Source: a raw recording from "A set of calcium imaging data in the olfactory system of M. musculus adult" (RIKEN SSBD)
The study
In vivo two-photon GCaMP imaging of sensory neuron cell bodies, their axon terminals in olfactory bulb glomeruli, and mitral/tufted cells, comparing activity during nasal airflow (natural breathing, artificial sniffing or continuous flow) and during odors at several dilutions.

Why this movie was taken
It is one trial of many, a narrow strip scanned fast (about 28 Hz) to follow single sniff cycles. A living, tracheotomized mouse receives artificial sniffing (one cycle per 0.6 s, inferred) and butyric acid 1:100 for 12 s. Onset is not recorded; about 55 s is inferred from sampled trials of the series, which would put the end near 67 s. GCaMP3 reports calcium in mitral/tufted cells (probably dendrites in glomeruli). Both panels show the same 199 x 24 µm strip, 0.66 µm per pixel. Top: fluorescence in gray, fixed contrast. Bottom: dF/F against the mean of 48-53 s (black no change, red to yellow to white increase, blue to cyan decrease), blurred 4 µm. 270 frames, 0.104 s apart, each the mean of 3 scans, from 48.0 to 75.9 s of an 81 s recording. No motion or bleaching correction, so drift, focus change or bleaching can mimic signal.

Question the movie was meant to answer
Does fluorescence in this strip change around and after the inferred odor period, where, in which direction, and does it vary with the sniff cycle?

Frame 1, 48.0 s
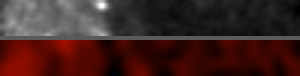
Mitral and tufted cells, the output neurons of the olfactory bulb, each send an apical dendrite into a glomerulus, where it branches into a tuft and receives glutamate from sensory axons that share one odorant receptor. Periglomerular and short-axon cells inhibit this exchange, so odor can raise or lower output. Sensory neurons are known from other work to respond to airflow pressure as well as odorants, so sniffing alone can drive the bulb rhythmically. Here a pump replaces nasal breathing, and the experiment asks what butyric acid adds to that drive, or takes away from it.

The strip crosses GCaMP3-rich, mottled neuropil about 70 µm long, probably part of one glomerulus filled with dendritic tufts, which ends abruptly at sparsely labelled tissue. The compact, bright profile at that border, several micrometres wide, may be a thick dendrite cut across or a small cell body.

The circuit is in its pre-odor state, about 7 s before inferred onset. Calcium in the neuropil sits slightly above its 48–53 s mean, with a weaker, patchy excess in the dim tissue. That could be one phase of sniff-driven activity, but a single frame cannot separate it from noise, drift or early bleaching.

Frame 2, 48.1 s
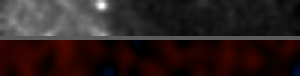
The circuit is still in its pre-odor state, and the calcium excess in the glomerular neuropil has fallen by more than half within 0.1 s, leaving the tufts only slightly above their 48–53 s mean. The weaker excess in the sparsely labelled tissue halves too.

A fall this quick argues against bleaching, which is gradual. It is within reach of calcium clearance and indicator release: GCaMP3 signals in heart cells decay in about 0.2-0.25 s (PMC4630588), so the tail of a sniff-driven rise could dim this much in one frame. Heartbeat or pump-linked tissue movement could also shift the focus and dim the neuropil this fast. The compact profile at the border holds its place, so there is no obvious sideways shift, but a change in depth remains possible.

One step of this size may also be noise. If the tufts follow the pump, the excess should return about every 0.6 s.

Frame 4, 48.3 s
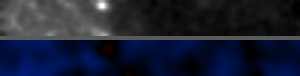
The mitral/tufted tufts are still in their pre-odor state, and calcium in the glomerular neuropil has gone from slightly above to slightly below its 48-53 s mean. The decline is patchy at 48.2 s and broader by 48.3 s. With the earlier fall, this makes a run of roughly 0.3 s, about half an inferred pump cycle, so single-frame noise is less likely to explain it all. Being below that mean is not evidence of inhibition: tufts that follow sniffs would dip below their average between calcium peaks.

The sparsely labelled tissue falls with the glomerulus, however. Shared sniff drive or out-of-focus neuropil light could cause this, but so could pump- or heartbeat-linked movement in depth. The compact profile at the border stays in place, with a weak excess beside it, which argues against a uniform dimming but could reflect a slight shift. A rebound within the next 0.3 s or so would suggest a sniff-locked rhythm, though movement could share it.

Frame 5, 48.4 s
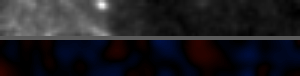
Calcium in the mitral/tufted tufts is returning toward its pre-odor average. The broad deficit across the glomerular neuropil at 48.3 s has mostly gone, leaving a patchwork just above and just below the 48-53 s mean. This is the start of the rebound a sniff-locked rhythm would predict, and an upturn rules out bleaching as the cause of the dip. GCaMP3 can brighten this fast when dendrites depolarize and calcium enters, but the tufts have only reached their mean, not an excess, so a cycle is not yet shown.

The sparsely labelled tissue recovers too, unevenly. Its strongest patch of excess is probably noise, since few photons and a low baseline inflate dF/F there. The shared recovery still fits tissue moving back into focus. An excess persists beside the compact border profile, on its sparse side, but the profile itself lies within about 0.2 µm of its average position, no more than its usual scatter, so a sideways shift is not shown. A clear excess near 48.6 s would strengthen the case for a 0.6 s rhythm, neural or mechanical.

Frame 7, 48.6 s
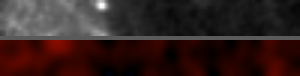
The mitral/tufted tufts have moved from their average into a modest calcium excess, still in the pre-odor state. The rise spreads across most of the glomerular neuropil by 48.5 s and is still present at 48.6 s, with its strongest patches shifting within the glomerulus. High calcium near 48.0 s, a dip near 48.3 s and this return make one swing of roughly 0.5-0.6 s, as the inferred pump cycle predicts. If it is neural, each sniff probably drives sensory axons to release glutamate, and calcium enters the tufts faster than it is cleared.

The sparsely labelled tissue rises too, so stray neuropil light, shared drive or pump-linked movement in depth all remain possible. The compact border profile stays near its baseline, which argues against a uniform brightness change, and the excess beside it has faded. One swing does not establish a rhythm; the next dip should come near 48.9 s.

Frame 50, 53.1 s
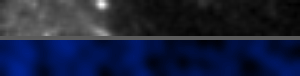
The mitral/tufted tufts still follow a pre-odor rhythm, about 2 s before inferred onset, so their low calcium now is the trough of a cycle and not inhibition. Across the glomerular neuropil, calcium is below its mean at 52.5-52.6 s, crosses it by 52.7 s, peaks at 52.8 s and is low again by 53.1 s. Since 48.6 s such peaks have recurred about every 0.6 s, the inferred pump period, swinging about 18% of baseline from trough to peak with no clear net change.

Averaged over these cycles, the climb and the fall each take about 0.3 s, so the shape does not by itself reveal calcium entry followed by slower clearance. Airflow-sensitive axons probably drive the swing. The sparse tissue cycles in step with the glomerulus, however, with no measurable lag, so shared drive, stray light or pump-linked movement in depth remain possible. The swing is weakest at the compact border profile, which argues against uniform brightening, and sideways movement is only a few tenths of a micrometre. An odor effect must now show as altered cycles or a shifted average.

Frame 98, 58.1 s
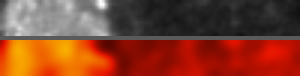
The mitral/tufted tufts have entered a strongly excited state that fits a response to butyric acid. The switch comes between 55.4 and 55.5 s, close to the inferred onset: within 0.3-0.4 s glomerular calcium climbs from the last pre-odor trough to nearly 60% above baseline, and it is highest near 56.3 s. The sparsely labelled tissue starts 0.1-0.2 s later and peaks near 57.0 s.

Even the glomerular trough, near 57.7-57.9 s, then stays about 21% above baseline, so this is not just a different sniff phase. The swing has grown to about 30%, still at 0.6 s. Probably each sniff brings odor that drives more glutamate release from sensory axons, and calcium, or slow GCaMP3 decay, carries over between sniffs.

The sparse tissue, in step with the glomerulus before odor, now lags by about 0.12 s: the glomerulus peaks roughly 0.09 s earlier in the pump cycle than before, and the sparse tissue slightly later. That delay weakens the earlier idea of stray light from this glomerulus or one shared movement, and suggests separately timed inputs, perhaps including out-of-focus neighbours. The compact border profile stays in place and changes little, arguing against uniform brightening or a large shift.

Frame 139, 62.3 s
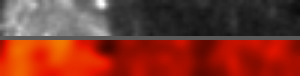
The glomerular response to butyric acid has weakened while its sniff rhythm persists, about 7 s into the inferred odor period. At 62.3 s, seven pump cycles after 58.1 s and at a similar phase, calcium in the mitral/tufted tufts is still well above baseline but lower across most of the neuropil. Peaks have fallen from about 52 to 40% and troughs from about 22 to 9%, so the swing is unchanged at about 30%. The 62.0 s trough is only about as high as a pre-odor peak, yet the cycle average is still some 25% above baseline. What faded is therefore part of a sustained component, probably through sensory neuron adaptation, synaptic depression or periglomerular inhibition.

Calcium falls by about 30% of baseline in the 0.3 s after a peak both early and now. The high 57.7-57.9 s trough thus goes with a higher starting peak, and incomplete decay between sniffs may have contributed along with continuing input.

The sparse tissue weakens less, by roughly a fifth in cycle average, and still lags by about 0.13 s. With the compact border profile nearly steady, this argues against uniform bleaching, though a local focus change remains possible.

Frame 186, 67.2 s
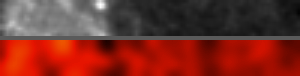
The odor response has settled into a nearly steady, sniff-locked state rather than fading further. At 67.1 s, eight pump cycles after 62.3 s, calcium in the mitral/tufted tufts is only slightly lower, and the 66.8-66.9 s trough is again 8-10% above the pre-odor mean. The loss of sustained excitation was therefore largely complete by about 62 s, but a cycle average of about 25% remains. Each sniff probably still delivers enough odor to drive glutamate release, with less input or more inhibition between sniffs.

The strongest calcium gains recur at the same two sites in the glomerulus. The sites that swing most during odor are largely those that swung most before it, so odor probably adds to a local pattern of sniff sensitivity already present, or follows where labelled dendrites are densest. The sparse tissue still lags, reaching its low near 67.0 s as the glomerulus climbs. The compact border profile returns close to baseline in the trough and has shifted by about 0.5 µm, so a small focus change cannot be excluded.

The slight fall by 67.2 s resembles ordinary post-peak decline, so it does not mark the inferred odor end near 67 s. Weaker peaks over the next cycles would.

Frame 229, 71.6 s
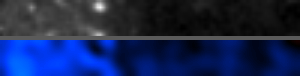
Glomerular output has switched from excitation to a lasting deficit, consistent with the end of odor near 67 s. After the 67.1 s peak no further peak follows: calcium in the mitral/tufted tufts decays with a time constant of about 0.33 s, crosses its pre-odor mean near 67.5 s and is about 21% below it by 68.2 s. It then stays at -22 to -25% through 71.6 s, with almost no sniff-locked swing, so this is not one trough. The tufts have probably lost the airflow-driven calcium seen before odor, through adapted sensory axons, depressed glutamate release or lingering periglomerular inhibition. In other bulbs, suppressive calcium responses to odor nearly always accompany a drop in glutamate (PMC8059884), which favors reduced input.

The sparsely labelled tissue behaves differently: it makes one more odor-sized peak at 67.8 s, sinks to its mean over about 3 s and keeps most of its pre-odor swing. The pump is therefore probably still running, and neither shared movement nor stray light from this glomerulus explains that rhythm.

The deficit ends at the glomerular border and is deepest where the pre-odor sniff swing was largest, as lost ongoing drive predicts and uniform bleaching does not. Fine processes stand out as surrounding neuropil dims. The border profile has drifted by nearly 2 µm, but most of the deficit was present before that drift.

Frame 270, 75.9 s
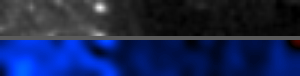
The glomerulus remains suppressed about 9 s after inferred odor end, but its sniff rhythm is back. A weak swing reappears in the mitral/tufted tufts near 72.5 s and grows: by 75 s peaks reach about -14% and troughs about -22%, roughly half the pre-odor swing. In the last cycle calcium climbs from a deep deficit at 75.3 s to a shallower one by 75.5-75.6 s, then sinks again by 75.8-75.9 s, never reaching the pre-odor mean across most of the neuropil. The pump-driven input has therefore partly recovered, while a tonic deficit persists; the same site is still lowest. Slowly recovering sensory axons or prolonged periglomerular inhibition could explain this.

The sparsely labelled tissue rises slightly above its mean beside the border and farther out, also peaking near 75.6 s. The lag seen during odor has gone, and both regions are back at their pre-odor phase. Odor therefore mainly advanced the glomerular peak, by nearly 0.1 s, and also delayed its neighbours slightly.

The border profile stays bright but is displaced, by about 2 µm near 72-73 s and 1.5 µm now, so movement could alter the local depth of the deficit. It does not readily explain the return of the rhythm, which the sparse tissue had never lost.

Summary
Mitral/tufted cells receive sensory-axon glutamate in their glomerular dendrites, where local inhibitory neurons shape it. From 48.0 to about 55.4 s, calcium in the glomerular neuropil cycled weakly every 0.6 s around its mean, in step with the sparsely labelled tissue, probably because airflow drives the axons.

Between 55.4 and 55.5 s glomerular calcium jumped, reaching its highest level near 56.3 s, as expected if butyric acid arrives on top of the sniff drive. Calcium at first stayed high between sniffs. By about 62 s peaks had fallen from roughly 52 to 40% above baseline and troughs from 22 to 9%, and the response then held steady, with strong sniff-locked peaks, to 67.1 s. Adaptation, synaptic depression or inhibition probably removed part of the tonic component.

Excitation then ended. Glomerular calcium crossed its mean near 67.5 s, was about 21% below it by 68.2 s and lay flat near -24% until about 72 s. A weak rhythm returned near 72.5 s, and the deficit had eased only partly by 75.9 s. Sparsely labelled tissue was also excited, declined to its mean over about 3 s and kept most of its pre-odor sniff swing throughout.

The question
Largely answered for this strip. Fluorescence rises across it from about 55.5 to 67.4 s, close to the inferred 12 s of odor, and in the sparse tissue stays raised for some seconds longer. The glomerulus shows the larger dF/F, but the detector offset was not subtracted, so the relative change in the dim tissue is probably understated. After odor the glomerulus drops below baseline; the sparse tissue falls only slightly below it. Fluorescence varies every 0.6 s, swinging about 18% in the glomerulus before odor and 30% during it. Afterward the glomerular cycle nearly vanishes from 68 to 72 s, then recovers to about half its pre-odor size.

The abrupt switches make bleaching an unlikely cause. The border profile drifted by up to about 2 µm, mostly after 69 s, when most of the deficit was already present. Three further trials of the field show the same rise, the same glomerular silence and a deficit of 16-21% with less displacement, in one of them almost none. The deficit is therefore unlikely to be a displacement artefact, although drift may deepen it here. No sniff or odor trace confirms timing.

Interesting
1. Odor added a tonic rise to a larger sniff swing, and only the tonic part faded. Peaks and troughs sank by similar amounts, about 13% of baseline, so the swing stayed at 30%. I am confident of the pattern, not the cause. Imaging axon terminals and tufts together, then blocking GABA receptors, would separate sensory adaptation from periglomerular inhibition.

2. The post-odor deficit developed within about 1 s, with a decay constant near 0.33 s, and abolished the glomerular sniff rhythm while the neighbouring tissue kept cycling. It was deepest where the pre-odor sniff swing was largest, as expected if the glomerulus lost its ongoing airflow-driven input. Suppressive calcium responses elsewhere usually accompany reduced glutamate release (PMC8059884), but inhibition remains possible. Glutamate imaging, clean-air trials and odor without sniffing would test it.

3. Odor shifted timing. The sparse tissue had no lag before odor, lagged by about 0.12 s during it and had none by 75 s, in all four trials. Most of this is a glomerular peak nearly 0.1 s earlier in the pump cycle; the sparse tissue is also about 0.05 s later. Mitral cells elsewhere fire about 60 ms earlier in the sniff during excitatory odors, whereas tufted cells barely shift (PMC7378796), so a mitral contribution is possible. The shift is reliable, its cause is not. Cycle averages from the original 28 Hz scans, aligned to recorded pump pressure across dilutions, would test it.

